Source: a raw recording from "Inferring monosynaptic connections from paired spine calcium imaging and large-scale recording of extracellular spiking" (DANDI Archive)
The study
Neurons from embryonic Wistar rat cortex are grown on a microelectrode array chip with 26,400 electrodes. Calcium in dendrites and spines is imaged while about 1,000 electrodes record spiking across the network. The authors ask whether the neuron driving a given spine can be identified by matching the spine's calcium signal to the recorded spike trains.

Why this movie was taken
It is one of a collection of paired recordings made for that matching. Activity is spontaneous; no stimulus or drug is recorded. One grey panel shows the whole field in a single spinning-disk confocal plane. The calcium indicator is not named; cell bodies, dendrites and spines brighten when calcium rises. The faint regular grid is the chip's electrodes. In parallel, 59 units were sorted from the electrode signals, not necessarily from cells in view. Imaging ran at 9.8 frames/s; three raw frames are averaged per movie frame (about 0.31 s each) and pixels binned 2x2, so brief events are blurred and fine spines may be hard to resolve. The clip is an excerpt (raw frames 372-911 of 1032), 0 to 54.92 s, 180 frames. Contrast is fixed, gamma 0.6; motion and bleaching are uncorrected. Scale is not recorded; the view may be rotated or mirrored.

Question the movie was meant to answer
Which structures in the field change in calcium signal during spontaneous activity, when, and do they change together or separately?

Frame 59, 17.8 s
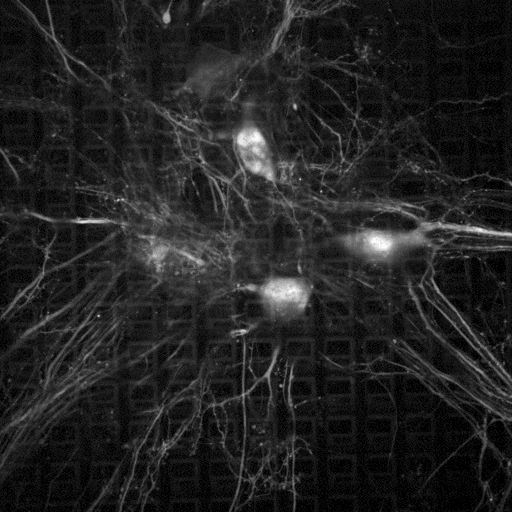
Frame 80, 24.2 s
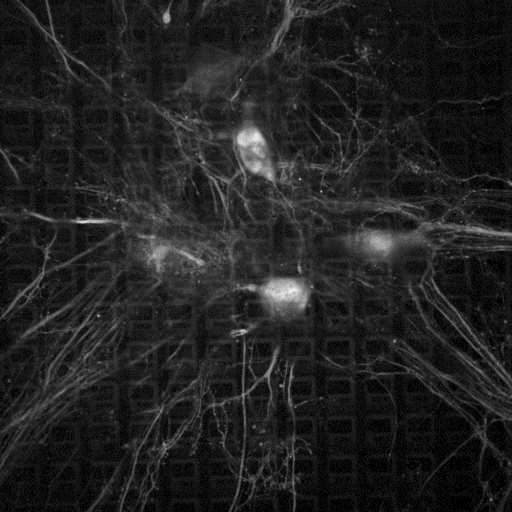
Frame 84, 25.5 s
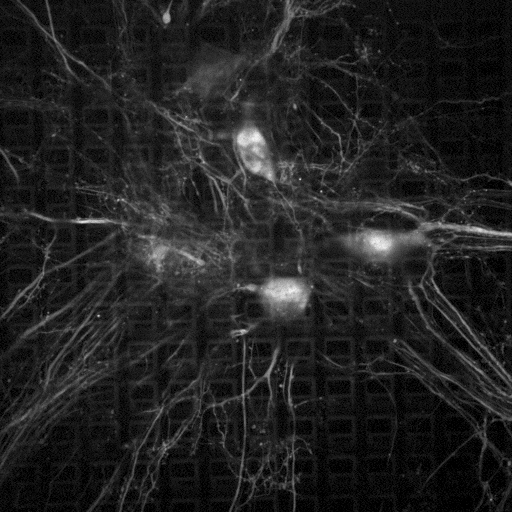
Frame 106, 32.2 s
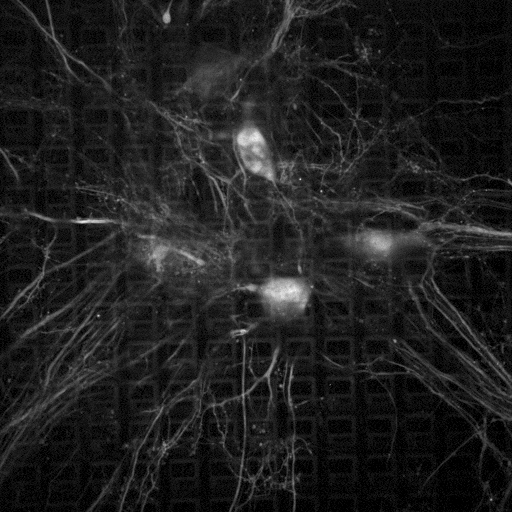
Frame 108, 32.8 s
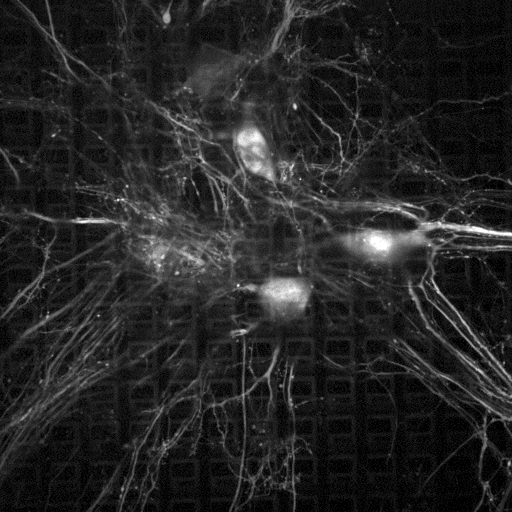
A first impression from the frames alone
Two intermingled arbors around the elongated soma light up in different events. At 17.2, 24.9 and 39.0 s a branched neurite to the upper right of the soma flares strongly. At 36.5 s, when the elongated cell is saturated, that branch stays dim and a different set lights up: horizontal processes to the right, two descending dendrites and a forked left dendrite. Much of what the notes call branches around the elongated neuron in broad bursts therefore probably belongs to other cells. This matters for the study, because a spine assigned to the elongated cell by proximity could belong to another neuron. It also leaves open how much the elongated cell itself spikes in broad bursts.

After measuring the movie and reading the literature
Interleaved branches belong to different neurons
In this rat brain-cell culture, branches tangled around one neuron light up in two separable patterns, one shared with that neuron's main dendrite and one shared with fibres far across the field, so lying next to a cell body does not show which cell a branch belongs to.

Cortical neurons in dense culture grow through one another, and most join the same network bursts. A fine branch beside a cell body may look like that cell's dendrite yet belong to another. No fill or z-stack was available, so what follows concerns shared activity; cell identity is inferred.

The observation holds. At 36.5 s the elongated cell gives its largest event: its soma saturates and a coherent set of processes lights, including the apical trunk, left fork, horizontal processes, two descending dendrites and a fine upper-right branch. The neighbouring upper-right branch, bright at 17.2, 24.9 and 39.0 s, rises 7.6 units against 292 for the first set; at 17.2 s the order reverses, 219 against 66. Of 15 events, 11 recruit both sets, two only the first and two only the second. The first reader missed that the upper-right area holds both sets side by side.

The strongest test used events kept out of pixel selection and references outside the tangle. All 23 components of the first set followed the apical trunk better, and all 25 of the second followed the distant right-hand bundle better. Seven regions of the first set also scale as a unit, as expected if activity invades one neuron's whole arbor. Selective activation within that neuron would have to spare a branch in its largest event and tie it to distant fibres, which is unlikely. The second set's parent is untested; the right-hand neuron is a candidate, but its soma clips, and several cells may contribute.

Two results limit the claim. Over half of the active pixels in the tangle (6,305 of 11,504) are mixed and cannot be assigned, and whole traces of the two sets correlate near 0.85.

The elongated cell does join broad bursts: its neurites rise in 11 of the second set's 13 events and not in the other two.

Could processing have produced this? Averaging three frames, binning and a single plane blur branches together and hide timing and out-of-plane connections, but would dilute a crossover, not create it. Drift is negligible. The excerpt covers 540 of 1,032 raw frames, so event rates may not be typical.

One of five other cultures (rec_15975302) shows an intermingled pair; one has separate cells; three show essentially nothing.

As biology this is ordinary. PMC6974354 shows branches of one neuron sharing events while another neuron's branch does not, and names such neighbours as a source of false local signals; PMC12121936 groups processes by activity. Only the instance is new. For spine matching, shafts are better assigned from events in which cells dissociate. The record does not mention this; the source paper was not found.

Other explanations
1. Branch-selective activation within the elongated neuron (about 4%). For: B lies beside A and no fill exists. Against: 25 of 25 B components follow a distant bundle better than the cell's own trunk, and B is undetected in the cell's largest event.
2. Haze or blurred pixels mixing signals (about 2%). For: 55% of active pixels are mixed. Against: mixing would blur the crossover, not create it; it survives ring subtraction.
3. Clipping or gamma (about 1%). Against: values linearised, unsaturated sets, two-way crossover.
4. Drift, focus or noise sorting (about 1%). Against: drift at most 0.15 px; held-out events agree; quiet-frame null 0 px.
Undecided: how many cells make up B. The left mat and lower-left fibres differ modestly from upper-right B (24.9 s ratio 0.45-0.52 v 0.71).

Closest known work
Nearest: PMC6974354 (opened in passages). In mouse V1 layer 5, branches of one neuron correlate at 0.92-0.96 while a branch of a different neuron correlates 0.13; branch-specific events are under 3%; it warns that processes of other labelled neurons can mimic local signals. Same logic and pattern; differs in sparse labelling in vivo with reconstruction.
PMC12121936 (opened in passages): groups axon and dendrite ROIs of one neuron by activity correlation and clustering. Same principle, other preparation.
PMC10515957 (opened in passages): demixing dense, overlapping neurons. Same problem, a method only.
PMC8815790 (not opened; abstract): unmixing neighbour contamination.
Left as new: only this instance in a burst-synchronised culture on a chip.

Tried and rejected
Whole-trace correlation maps (the first reader's suggestion) separate poorly, as A and B correlate about 0.85; event profiles work better. Clustering gave silhouette 0.50 at k=2, 0.51 at k=3 and less above, so it does not count cells; k=3 also merged a blurred patch at about (212,80) with A, although that patch has its own profile, strongest at 27.9 s. Naming B's parent from the right soma centre failed through clipping.

